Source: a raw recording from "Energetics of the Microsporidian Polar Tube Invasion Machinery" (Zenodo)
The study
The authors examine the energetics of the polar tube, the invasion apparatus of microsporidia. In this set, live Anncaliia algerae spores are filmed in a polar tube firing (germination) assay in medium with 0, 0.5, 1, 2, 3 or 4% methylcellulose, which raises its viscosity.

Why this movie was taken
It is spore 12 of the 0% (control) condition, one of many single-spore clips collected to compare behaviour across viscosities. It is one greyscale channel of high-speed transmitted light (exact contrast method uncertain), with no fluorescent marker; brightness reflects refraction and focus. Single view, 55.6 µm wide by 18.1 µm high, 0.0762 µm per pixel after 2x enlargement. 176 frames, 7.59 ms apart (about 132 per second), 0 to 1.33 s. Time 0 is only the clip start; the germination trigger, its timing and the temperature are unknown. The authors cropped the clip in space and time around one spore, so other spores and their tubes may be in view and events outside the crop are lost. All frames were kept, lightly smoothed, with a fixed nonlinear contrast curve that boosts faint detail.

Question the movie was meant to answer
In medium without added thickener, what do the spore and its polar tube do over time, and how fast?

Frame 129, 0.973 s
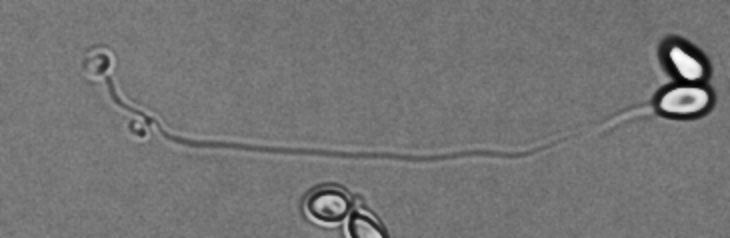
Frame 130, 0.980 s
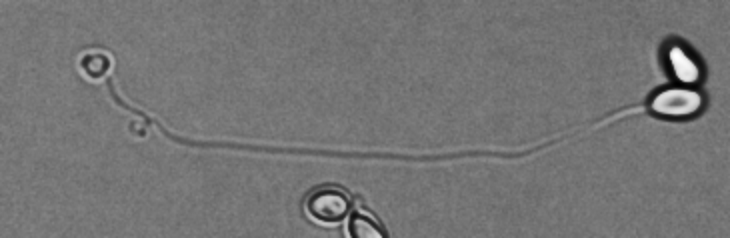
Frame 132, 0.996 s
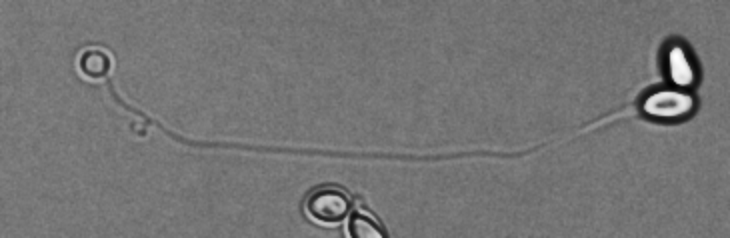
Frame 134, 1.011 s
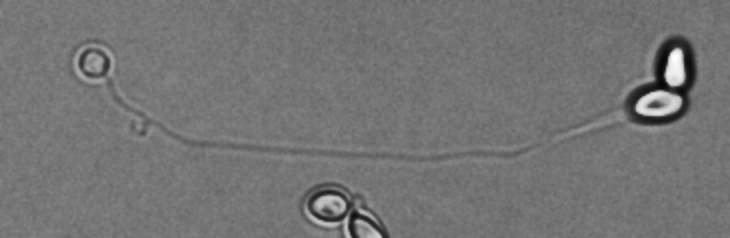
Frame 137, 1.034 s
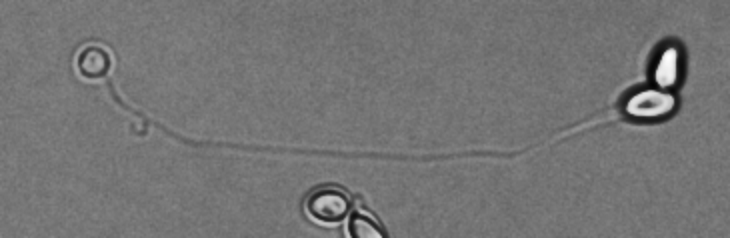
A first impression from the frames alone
The shaft loses over half its contrast within about 0.1 s, apparently along its whole length at once. Seen: the dark shaft is strong at 0.912 s, weaker at 0.950-0.980 s and faint by 1.011 s, with no obvious front travelling from spore to tip in the sampled frames. The pale spores nearby keep their contrast. A discrete cargo plug leaving should clear the spore end first. Inference: the whole tube may narrow as pressure drops, or its contents may be progressively diluted, or a front may cross in less than one frame. Narrowing would also squeeze contents toward the tip.

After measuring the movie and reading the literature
Infection tube pales as its cargo bursts out
In three of three spores filmed in plain medium, the hollow infection tube lost contrast within about a tenth of a second as a droplet of cargo appeared at its tip; the loss was not simultaneous along the tube, and its direction differed between spores.

First, what went against my reading. I expected dilute fluid to sweep the tube from spore to tip. Spore 14 fades the other way, distal half first. In spore 8 the spore-first order holds at the start of the fade only. In the main movie it holds in the middle of the fade, not at its start or end, and the speed rests on about two frames. Two movies in thickened medium may show blurred droplets without a fade. A general front is therefore not established.

What is seen: a microsporidian spore shoots out a hollow tube, pauses, then releases its contents as a droplet at the tip. In the main movie the shaft is equally dark for some 60 frames, then loses 66% of its display contrast between frames 125 and 137, starting as the droplet appears. All 10 bins fall, by 57-74%. With a clear droplet at 0% methylcellulose, the shaft faded in 3 of 3 spores: strongly in spores 12 and 8, partly in spore 14 (7 of 10 bins). In the one spore clearly without a droplet it did not fade.

Could processing have made this? Not the fade in the main movie: background and pale spores stay constant, and the profile only scales in amplitude (r at least 0.998). The asinh display alters the percentage (65-79% under assumed scales), and smoothing plus averaging into bins blurs any sharp front. The crop hides nothing in the traced part. Focus shift is unlikely there, but cannot be excluded in spores 8 and 14, where the tube or its focus moved.

'At once along its whole length' is partly wrong. The distal shaft, 20% darker beforehand, fades first to the level of the rest; then the spore end leads by one to two frames; the second half of the fade is synchronous at 7.6 ms.

What is untested: cause. Contents leaving and the tube narrowing both fit, and an unresolved tube cannot separate them. Distal-first fading favours pressure release from the tip; spore-first fading favours flow. Each occurs.

The source paper, in the passages read, follows tube length and models expulsion by spore buckling, without tube contrast. The nearest result, cryo-tomography of Vairimorpha necatrix, shows wide filled and narrow empty tubes but no time order. What remains new is a live time course tied to droplet release, in three A. algerae spores. The missing test is raw, faster, focus-controlled phase imaging with wall and cytoplasm labels in more spores.

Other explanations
(a) Narrowing as pressure is released from the opened tip, about 0.35 as main cause. For: distal-first start in spore 12 and distal-first order in spore 14; narrow empty tubes known by cryo-ET in another species. Against: spore-first middle of the fade in spore 12. Width is below resolution, so untested. 
(b) Focus shift of the shaft, about 0.12. For: the spore is pulled about 4 um and loops straighten; in spore 14 a dark/bright node near the spore moves and in spore 8 the tube moves sideways by up to 4 px. Against, in the main movie: constant profile shape, halo spacing and lateral path, and a stable end level. No z-stack, so not directly testable. 
(c) Exposure, background or display change, below 0.01. 
(d) Strictly simultaneous change: rejected for the early half of the fade in the main movie; not rejected for the late half.

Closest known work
Nearest: PMC10931468 (opened, passages): cryo-ET of Vairimorpha necatrix; cargo-filled tubes over 120 nm, empty tubes narrower with thicker wall; wall proposed to contract after ejection. Same: filled-to-empty change. Differs: static, order stated to be hypothetical, other species. What is left as new: a live time course of the shaft's loss of contrast and its tie to droplet release. 
PMC7526891 (opened, passages): same species, phase contrast at 14-50 fps, static phase 790 +/- 360 ms then cargo expelled; no shaft fade in passages read. 
PMC10942582 (opened, passages): source; abrupt second-stage expulsion. 
PMC10468886, PMC10381864 (opened, passages): reviews; tube stretches up to 600 nm for cargo. 
PMC10865828 (not opened).

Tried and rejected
Two shaft traces failed (a check error; a check lay 15-26 px off the shaft; numbers discarded), fixed in a check. Droplet sizing failed in a check and is unreliable before frame 130 and after 150; not used. First spore 8 track flipped sign after frame 191; redone in checks. The already-fired control tube in spore 8 did not fade but its trace was rough. Texture measure returned zero in the 2% movie; replaced by path amplitudes in a check. Spore-core area is confounded by rotation. A general spore-to-tip front, claimed in my first draft, is withdrawn after a check.

